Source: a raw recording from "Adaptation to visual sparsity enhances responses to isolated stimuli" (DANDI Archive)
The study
The authors image genetically targeted neurons of the motion-vision pathways in the optic lobe of living, head-fixed female Drosophila (2-7 days old) while the fly views light and dark patterns, and ask how these neurons adapt to stimulus sparsity, that is, whether contrast changes are rare and isolated or dense.

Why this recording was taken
It is one of many in the collection, not chosen for what it shows. Mi1 neurons (ON-pathway medulla cells) express GRAB-ACh3.0, brighter with more extracellular acetylcholine (w-/+; GACh3.0/+; R19F01/+). One two-photon plane, 930 nm. Top: fluorescence. Bottom: change from each pixel's clip median (grey none, white brighter, black dimmer; ±93.2 raw units). First 59.62 s of a 15 min recording; 5 raw frames averaged per frame, about 0.38 s apart at the stated 13 frames/s (the file also carries a conflicting 3). Smoothed, more strongly in the bottom panel; background subtracted; bleaching uncorrected. Alignment jumps were undone in 17 raw frames; remaining whole-image jumps or paired black and white edges may be motion, and faint stripes stray light. Stimuli, their times and scale are not recorded; orientation is uncertain.

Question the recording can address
Does the acetylcholine signal at these cells change during the first minute, and if so where, when and how uniformly?

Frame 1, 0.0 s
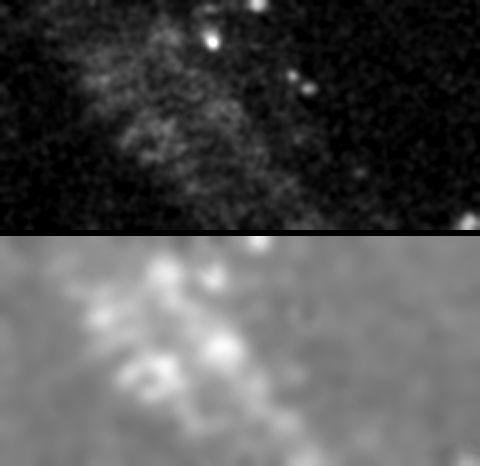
Mi1 neurons sit in the fly's ON motion pathway, one per medulla column. From other work, their main lamina partner, L1, contacts them through inhibitory glutamatergic synapses, so light onset excites Mi1 largely by lifting inhibition, while L3 adds cholinergic contacts (PMC8967382). Mi1 itself is cholinergic and contacts T4 (PMC5435463), where direction selectivity first emerges. GRAB-ACh3.0, a muscarinic-receptor-based sensor on Mi1 membranes, brightens when it binds acetylcholine outside the cell. It could therefore report both transmitter arriving at Mi1 and transmitter that Mi1 or its neighbours release, but not voltage or calcium. The experiment asks how this signal behaves, and ultimately adapts, as contrast changes become sparse or dense.

At the start, the sensor-bearing neuropil is already about 60% above its one-minute median. Raised fluorescence is concentrated in patches along two roughly parallel strands, probably arbors in two medulla layers that run across many columns, with weaker elevation between them. Acetylcholine may be high locally, perhaps after a visual or laser-onset response, but early bleaching would also make the first frame bright, especially where the sensor is abundant. The compact bright spots beside the neuropil may be sensor accumulations, cell bodies or autofluorescence; some are also elevated, while the small pair farther out is almost unchanged. Only the time course can separate release from bleaching or movement.

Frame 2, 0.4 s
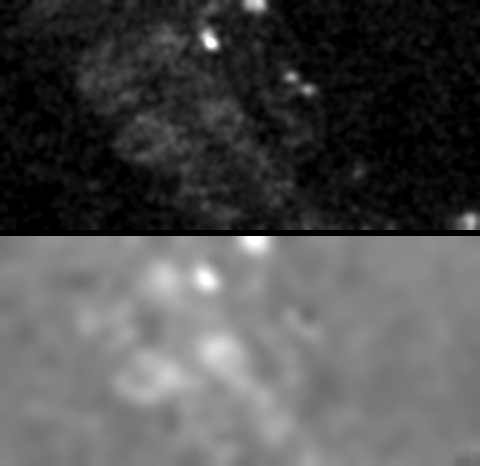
The sensor on the Mi1 arbors loses much of its initial excess within about 0.4 s. The fall covers both strands but is uneven: the patches along the outer edge of one strand drop almost to their one-minute median, while the ring-like patch and the largest patch of the other strand dim but stay clearly raised. Acetylcholine is probably being cleared by acetylcholinesterase after an earlier release, with the sensor's own unbinding limiting how fast the signal can fall. Rapid bleaching at laser onset remains an alternative.

The nearest compact spot does not fade with the neuropil and instead looks sharper and brighter, which argues against a simple drop in laser power. However, it and its neighbours shift slightly together, and the small outlying pair gains light and dark edges, so the tissue moved. Movement, including a small focus change, could explain the spot's gain and some of the uneven neuropil loss, so I would not read the spot as acetylcholine release.

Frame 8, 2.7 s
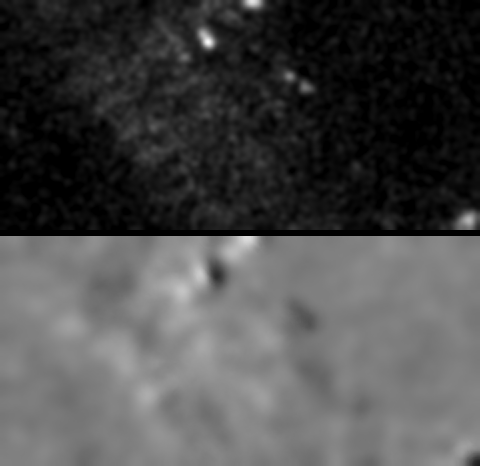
The sensor on the Mi1 arbors finishes most of its early decline by about 1.2 s, so by 2.7 s only faint, patchy excess remains. The fall is quick, then flattens, as expected if acetylcholine from an earlier release is cleared, though fast initial bleaching would look similar. One patch behaves differently: the largest one, on the strand nearer the compact spots, dims with the rest, brightens modestly around 1.9-2.3 s, then fades again by 2.7 s. The ring-like patch shows no matching rebound. Bleaching cannot produce a rise, so this is possibly a local acetylcholine pulse, but it is small and a focus change could also cause it.

The last fade is less trustworthy because the tissue shifts at 2.7 s: the nearest compact spot acquires paired bright and dark edges, and the neuropil's outer margin brightens on the same side. I would not read that margin as new release.

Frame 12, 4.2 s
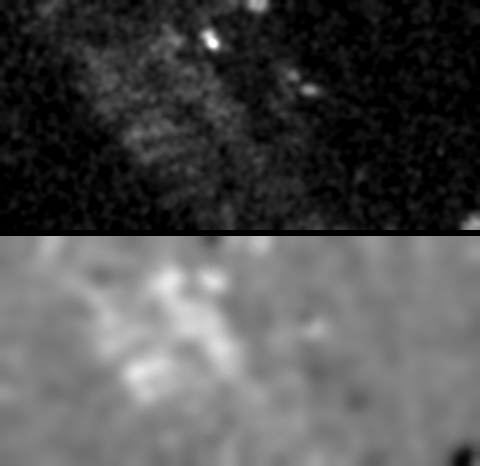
The sensor on the Mi1 arbors brightens abruptly between 3.8 and 4.2 s, from about 14% to 43% above the neuropil's one-minute median, very probably because acetylcholine is released across many columns at once. The strand nearer the compact spots lights up as a nearly continuous band, while the outer strand responds most in one patch and more weakly elsewhere. Release is therefore either uneven or unevenly reported, since sensor density also sets brightness. Three of four other flies carrying the same sensor also brighten at this time after the recording starts, so a timed visual stimulus shared across columns is the likeliest driver, although its timing is not recorded here. The rise is confined to the neuropil, with no change in the surrounding dark field, which argues against stray screen light.

Bleaching cannot explain the rise. Its layout recalls the first frame, which makes an acetylcholine contribution to that early signal more plausible.

The tissue lurches at 3.1 s, doubling the compact spots, so changes there are not release. It is largely back in place by 3.5 s, with only faint neuropil excess through 3.8 s. At 4.2 s the spots shift only slightly and the neuropil gains without matching dark edges. A focus change could add to the rise, but would not be expected at the same time in different flies.

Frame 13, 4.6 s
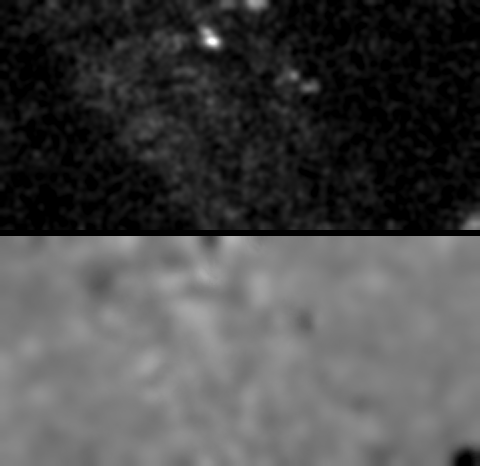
The sensor on the Mi1 arbors loses nearly all of its 4.2 s brightening within about 0.4 s, so the event lasted roughly one averaged frame. The neuropil as a whole falls from about 43% to 2% above its one-minute median, with only a faint residue on the strand nearer the compact spots and in the outer strand's strongest patch. Bleaching cannot explain a rise and fall this brief. Acetylcholine was probably released as a short pulse, ended by acetylcholinesterase and diffusion.

The speed is striking. In cultured cells GRAB-ACh3.0 releases its ligand over roughly half a second, so about half the signal might be expected to remain. However, the matching pulse in other flies also loses most of its height by the next frame, so a focus change peculiar to this fly is unlikely to be the main cause. A light-off or dark phase that drops acetylcholine below its resting level would probably sharpen the fall. The nearest compact spot and one of the outlying pair also lose some brightness with the neuropil, so a small focus contribution remains possible.

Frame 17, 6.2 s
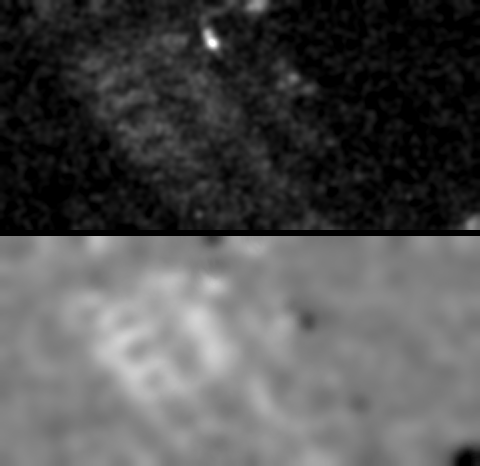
The sensor on the Mi1 arbors brightens again in two steps, probably as acetylcholine rises modestly and is then released around many columns at once. The neuropil stays close to its one-minute median at 5.0 s, is about 13-18% above it at 5.4-5.8 s, then jumps to about 41% at 6.2 s, as high as the 4.2 s pulse and 1.9 s after it. The strand nearer the compact spots leads at 5.8 s, and both strands are clearly raised by 6.2 s. The outer strand joins along much of its length as linked patches around dimmer gaps, possibly reflecting columnar arbors. The overall layout closely resembles the 4.2 s pulse, as expected if the same columns answer a repeated full-field input.

The nearest compact spot changes little while the arbors brighten, and one outlying spot stays below its median, so neither laser power nor a general focus gain easily explains the rise. The same second pulse appears at this time in three of four other flies with this sensor, which favours stimulus-driven release over drift.

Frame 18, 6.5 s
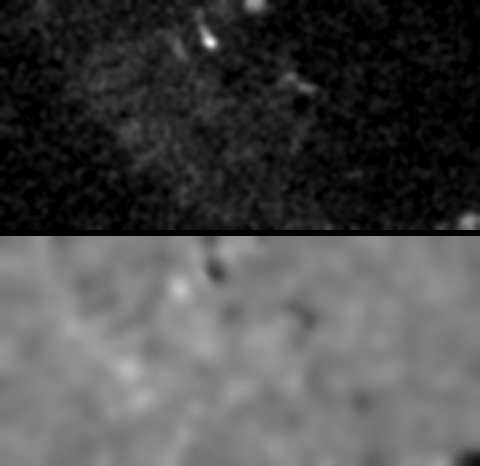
The sensor on the Mi1 arbors loses most of its 6.2 s brightening by 6.5 s, probably because a short pulse of acetylcholine is over. The neuropil as a whole drops from about 41% to 9% above its one-minute median. Both strands drop together: the band nearer the compact spots keeps only a faint residue, and the outer strand's linked patches shrink to two small raised areas along its margin. As at 4.6 s, the loss is faster than the sensor's known unbinding would predict. The same pulse also falls quickly in other flies, so the fall probably belongs to the response, perhaps helped by a dark phase that lowers acetylcholine further.

A faint streak now lies beside the nearest compact spot and has much the same slant. It is probably a displaced copy of that spot, made if the tissue jumped during part of the averaging, rather than a new release site. The outlying pair also smears into a short line. A brief sideways jump would blur the arbors but not erase most of their summed excess, so movement is a minor part of this fall.

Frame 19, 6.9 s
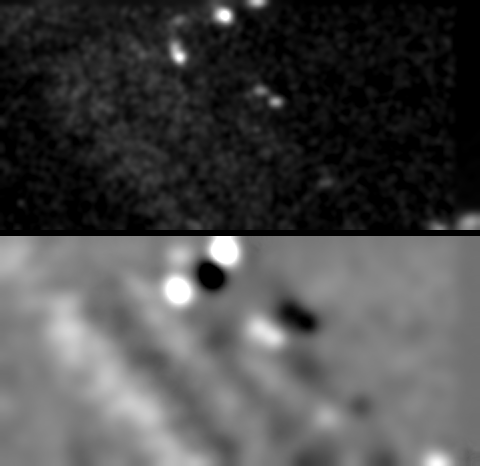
Acetylcholine around the Mi1 arbors is probably back near its one-minute median at 6.9 s, although the whole field is displaced and looks otherwise. The nearest compact spot, its neighbour at the field's edge and the outlying pair all move together by about the same distance and keep their shapes. The spots and pair leave dark copies where they usually sit, while the two strands become alternating light and dark bands. The broad light band along the outer strand is therefore sensor-bearing membrane in a new place, not columns releasing transmitter. Once the displacement is allowed for, the neuropil shows no overall excess, so the 6.2 s pulse has been cleared within about 0.8 s.

The nearest spot now lies where the faint streak appeared at 6.5 s, confirming that the streak was its displaced copy. However, a blank margin has opened on the trailing side, so the jump may come from image alignment rather than from the tissue movement I assumed. The sharp spots suggest that focus is largely preserved.

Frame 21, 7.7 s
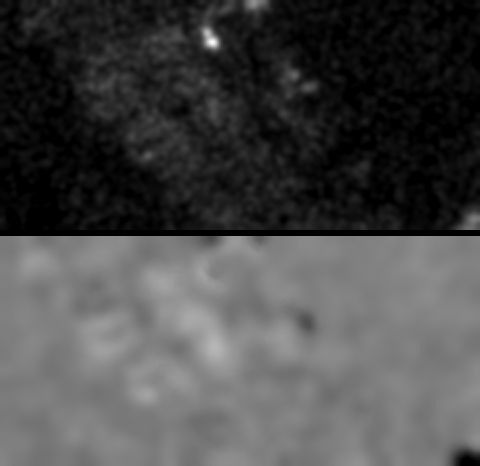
The sensor on the Mi1 arbors can be read directly again at 7.7 s, and it shows a modest, patchy excess of about 10%, so acetylcholine is probably starting to rise around a subset of columns. The strand nearer the compact spots is brightest, with its largest patch leading, while the outer strand shows two fainter groups of looped patches around dimmer centres. Early bleaching does not explain this, because the same neuropil lay close to its median at 5.0 s.

The tissue image returns to its usual position through 7.3 s, when each spot appears in both places because the averaging spans the jump. The outer light band fades with those copies and is gone by 7.7 s, supporting displacement as its main cause. With the displacement allowed for, the neuropil was near its median at 6.9 s and shows no clear excess at 7.3 s, so this is more likely a small new rise than signal persisting since 6.2 s.

The nearest spot is now almost at its median and one outlying spot is below it, which argues against a global brightness change. A small focus shift remains possible.

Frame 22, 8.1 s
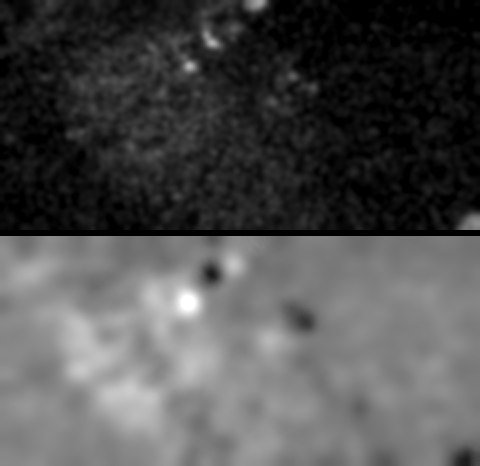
Acetylcholine is probably released around the Mi1 arbors for a third time at 8.1 s, about 1.9 s after the last pulse, although a jump of the tissue image disguises it. The neuropil summed with its margins, which a sideways jump hardly changes, climbs from about 5% to 25% above its one-minute median between 7.7 and 8.1 s. The near-even spacing of 4.2, 6.2 and 8.1 s suggests a repeating visual stimulus, and two of four other flies with this sensor brighten at 8.1 s too.

The pattern within the neuropil is less trustworthy. The nearest compact spot appears twice: a dimmed remnant at its usual place and a strong copy toward the neuropil. Its neighbour at the field's edge and the outlying pair also gain faint copies offset in much the same direction, so one shared displacement explains them better than release at each. The new light band along the outer strand's far margin is therefore probably partly displaced membrane, and the blurred patch in the strand nearer the spots does not show that release there is weaker.

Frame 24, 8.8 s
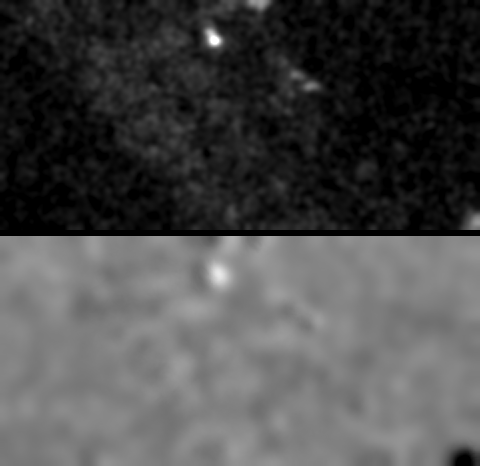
The acetylcholine signal at the Mi1 arbors falls back after the 8.1 s pulse, so the transmitter has probably been cleared. Most of the fall happens by 8.5 s while the image is still doubled: the spots show much the same paired copies as at 8.1 s, yet the neuropil's summed excess has dropped from about 25% to 9% and the strand nearer them has faded, leaving mainly the displaced outer band. A change in displacement alone therefore does not explain the loss. By 8.8 s the copies and that band are gone, supporting my earlier view that the band was mostly shifted membrane, and the neuropil lies within a few percent of its one-minute median. The decline is about as abrupt as those at 4.6 and 6.5 s.

The nearest spot now exceeds its median while the neuropil is low, and it sits slightly farther from the arbors. Small depth or sideways shifts may therefore change the spot's brightness independently of the sensor in the arbors.

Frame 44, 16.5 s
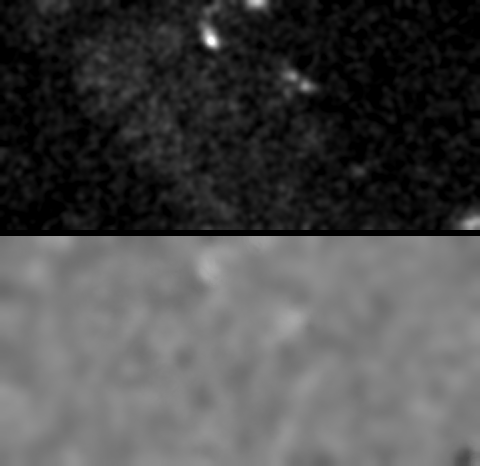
The Mi1 arbors go through four more short rises in sensor brightness, so acetylcholine is probably still being released in regular pulses across many columns. At 10.0 s the neuropil reaches about 20% above its one-minute median, brightest as a band in the strand nearer the compact spots, with weaker patches along the outer strand. It then rises again at 12.3, 14.2 and 16.2 s, to about 15-19%. The layout at 12.3 and 14.2 s is much like the earlier pulses, and the 16.2 s rise is more diffuse. Between them the arbors return to within several percent of their median, and by 16.5 s they are there again. Each lasts one or two averaged frames, so clearance remains fast.

The spacing of roughly 2 s continues the run that began by 4.2 s and fits a repeating visual stimulus. Three of four other flies with this sensor pulse at nearly the same times. These pulses are smaller than those at 4.2 and 6.2 s, but the other flies show no consistent decline, so I would not call it adaptation. The nearest spot brightens at times without the arbors, as at 15.4 s, so spot and arbors do not simply trade brightness through focus.

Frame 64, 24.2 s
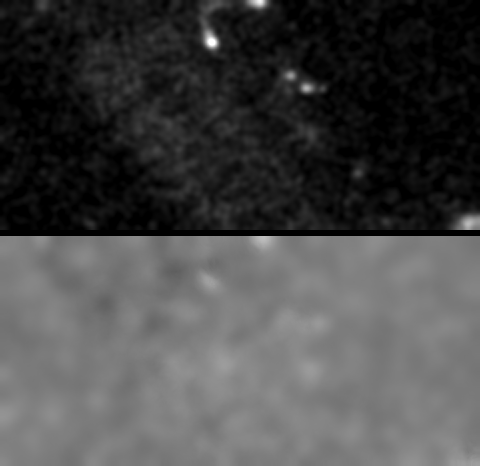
The acetylcholine signal around the Mi1 arbors stays near its one-minute median from 16.5 to 24.2 s, with no rise shared by the two strands in any frame. The pulses that had come about every 2 s through 16.2 s therefore stop. The visual stimulus has probably changed, perhaps to a blank or weaker pattern, because three of four other flies with this sensor also lose their regular pulses at this point. Weak patches, such as those in the near strand at 19.2 and 23.1 s, do not persist and are no clearer than the background mottling. Release and clearance are probably close to balance, though this cannot distinguish silence from steady, low release.

The nearest compact spot gains paired light and dark edges at 17.7 and 19.2 s, then a smaller offset, so the tissue shifts slightly without the arbors brightening. Small movements therefore do not always mimic release. By 24.2 s a thin curved process leads from that spot toward its neighbour at the field's edge, suggesting that both may belong to a sensor-bearing neurite, perhaps a cell-body fibre.

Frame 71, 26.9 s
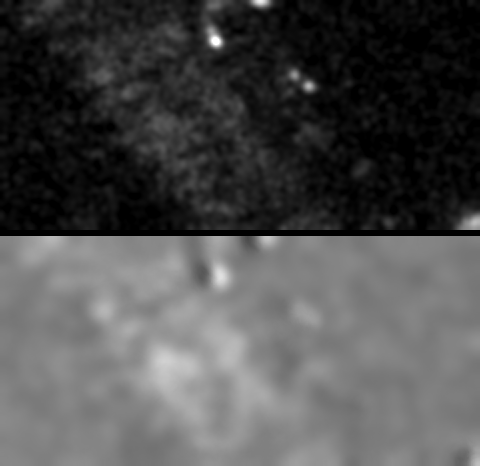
Acetylcholine is probably building up again around the Mi1 arbors, slowly and from a few sites, ending the quiet stretch. Two weak patches, one in each strand, appear by 24.6 s and stay in roughly the same places, unlike the earlier mottling. They strengthen and partly join by 26.2 s. By 26.9 s the excess covers much of the neuropil, with the strongest patch on the side away from the compact spots and linked patches looping around a dimmer centre, probably tracing column-by-column arbors. A climb over more than two seconds is slower than the sensor's binding, so sustained or repeated release fits better than one pulse.

The tissue slips sideways at 26.5-26.9 s, giving the nearest spot and its neighbour paired dark and bright edges, so the sharpest late gains are partly suspect. The 26.2 s rise is firmer: that spot then lies almost at its median, and no shared displacement is evident. A slow focus drift remains possible.

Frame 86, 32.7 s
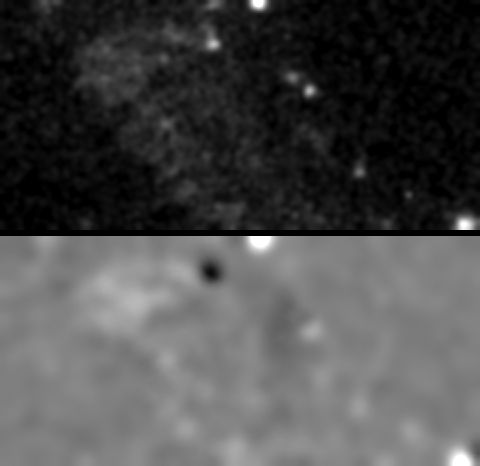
Acetylcholine around the Mi1 arbors probably peaks at 27.3 s, when the sensor in both strands, including the end that had stayed low, lifts the neuropil to about 41% above its one-minute median. It falls to about 25% at 27.7 s and 9% by 28.1 s, a slower loss than after the early pulses and closer to the sensor's unbinding. The four other flies with this sensor also peak within about 1.5 s of this time, so a shared stimulus is likelier than focus drift.

A weaker excess then stays mainly in the half of the neuropil away from the end that brightens later, until about 30.4 s. At 31.2 s it moves along the outer strand, and by 31.9-32.3 s it is concentrated at the opposite end. Release may be following a local stimulus across neighbouring columns, though slow drift of the plane could also do this. At 31.9 s the nearest spot lies close to its usual place, so sideways motion does not readily explain the local excess.

At 32.7 s that end is still raised, but the tissue has now moved: the nearest spot shifts toward the arbors and dims while its neighbour at the field's edge comes into view, and small spots sharpen farther out. The excess was there before this shift, so some local acetylcholine is probable.

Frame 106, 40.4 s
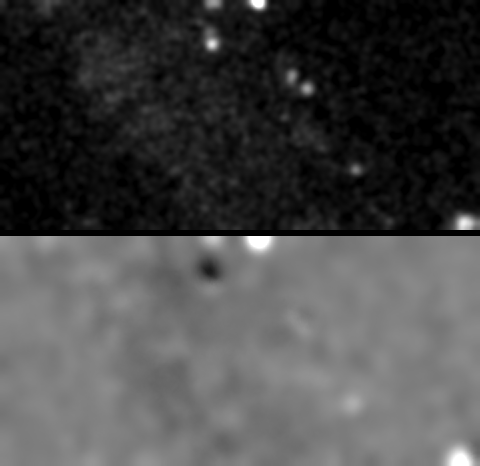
Acetylcholine probably remains raised at one end of the sensor-bearing neuropil, then surges there at 38.8 s. The patch raised at 32.7 s persists, more compact, at 33.8 s after the spots have moved most of the way back, then fades by about 35.4 s and leaves only weak mottling through 38.5 s. At 38.8 s the same end brightens in a single frame, strongly and with a second patch farther along the outer strand, while the opposite end hardly changes. The neuropil as a whole rises about 25%. It keeps roughly half of this at 39.2 s, and the excess is gone by 39.6 s. The spots shift only slightly at 38.8 s, so sideways motion does not readily explain the rise. The four other flies with this sensor also brighten at 37.7-39.2 s, which makes a timed, local visual stimulus the likeliest cause.

By 40.0-40.4 s much of the neuropil lies about 13% below its one-minute median. Reduced release after the bout is possible, as is drift, because the nearest spot moves inward from its usual place as its edge neighbour enters the field. A displacement like that at 32.7 s now occurs without raised arbors, so movement alone need not mimic release.

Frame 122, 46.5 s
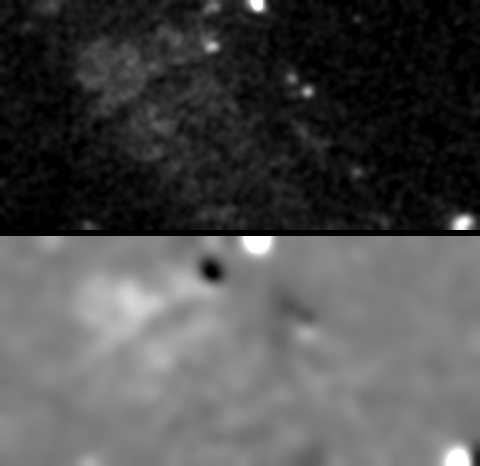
Acetylcholine probably rises again around columns at the end of the neuropil that responded at 33.8 and 38.8 s, after several quiet seconds. From 40.8 to 43.8 s the Mi1 arbors stay roughly 10% below their one-minute median, then recover partly, with only a brief, weak rise at the responsive end at 45.0 s. By 46.5 s the sensor brightens strongly at that end in looped patches, with a weaker band reaching toward the nearest compact spot and fainter patches along the outer strand. The opposite end barely changes, so the response is far from uniform, as expected if the input drives only some columns or the plane cuts them unequally.

The tissue shifts at about the same time, slightly farther than at 40.4 s. However, the spots have already shifted and the nearest one has dimmed at 46.2 s, when the responsive end is still at or below its median. The brightening comes one frame later, so the shift and any depth change that goes with it do not readily explain it. The four other flies with this sensor also brighten at 45.8-47.3 s, as expected from a shared stimulus.

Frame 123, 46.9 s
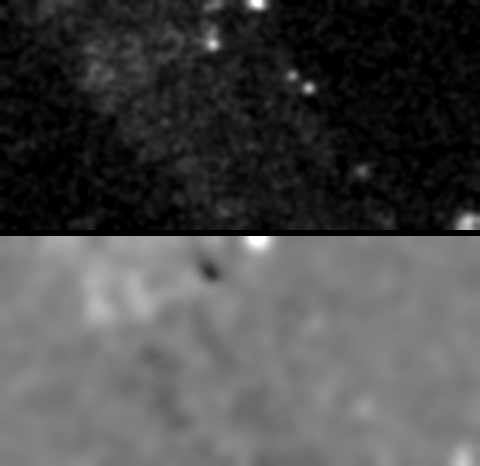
Acetylcholine is probably being cleared around the Mi1 arbors, and the most responsive columns keep their signal longest. At that end, the sensor keeps perhaps half of its 46.5 s excess, now split into two patches with a dimmer gap, and the band toward the nearest compact spot is faint. A partial fall over about 0.4 s fits the sensor's known unbinding better than the near-complete losses at 4.6 and 6.5 s, so brief release at this end remains plausible.

The outer strand loses its excess altogether. It lies slightly below its one-minute median in places, but it was about as low at 45.0-45.8 s, so it has simply returned to its recent level. Its complete loss is again fast for the sensor, and movement may contribute.

The nearest spot and outlying pair move partway back, whereas the spot at the far corner moves outward and a faint one at the opposite corner disappears. The tissue therefore does not shift as one rigid sheet; distortion, tilt or a depth change could alter which membrane is sampled, so the two-patch pattern need not mark separate release sites.

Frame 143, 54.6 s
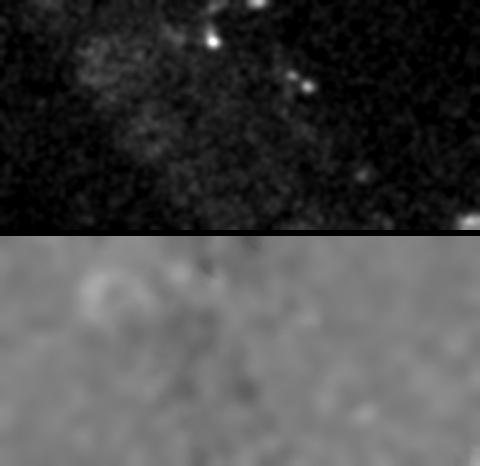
Acetylcholine around the Mi1 arbors probably falls below its resting level after the 46.5 s event, then rises weakly again at the same responsive end. The sensor's two-patch excess is gone by 47.3 s. From about 47.3 to 48.8 s most of the neuropil, not only that end, lies 12-19% below its one-minute median, lower than just before the event, and it returns to within a few percent by about 50.0 s. Bleaching alone would not recover, so this dip may reflect reduced release, though slow focus drift could do the same. A similar dip followed the 38.8 s bout, which makes a link to the response more plausible.

At 51.9 s the tissue shifts much as before: the nearest spot dims sharply and its edge neighbour brightens, yet the arbors stay near their median. That weakens movement as the explanation for the 46.5 s rise.

By 53.5 s the responsive end brightens faintly while the spots lie almost at their medians, and at 54.6 s the excess forms a loop around a dimmer centre, perhaps columnar arbors. The rest of the neuropil stays flat or dips slightly, so any release is local and small.

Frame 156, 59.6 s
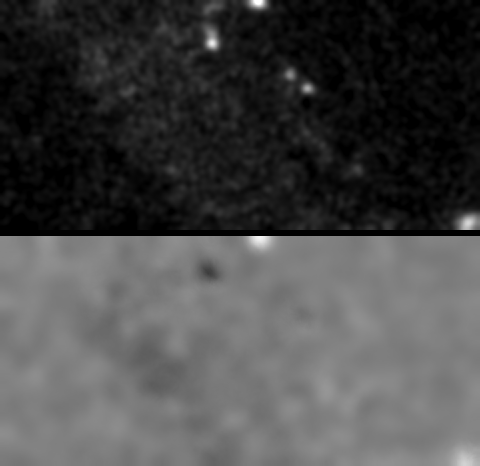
Acetylcholine probably surges once more around columns at the responsive end, an event as strong there as the one at 38.8 s. The faint loop at 54.6 s fades at 55.0 s, then strong, merged patches appear within one frame at 55.4 s, with a weaker band reaching toward the nearest compact spot, while the opposite end of the neuropil hardly changes. That spot stays almost at its median, so sideways motion explains this poorly. Some focus change is still possible, because the outlying pair trades brightness and a thin process sharpens nearby. The four other flies with this sensor also brighten at 55.0-56.2 s, which favours a shared stimulus.

At 55.8 s the responsive end has already lost its excess, and a weaker patch is raised farther along the outer strand, possibly as the stimulus moves to neighbouring columns. From 56.5 to 58.9 s the whole sensor-bearing neuropil lies about 20% below its one-minute median, a longer dip than after 46.5 s. Reduced release could cause it, with some drift or slow bleaching. At 58.9 s the spots shift strongly without raised arbors, again separating movement from these rises.

The minute ends about 10% below the median. Early episodes involved both strands along most of their length; later ones favour one end, probably through localized visual input.

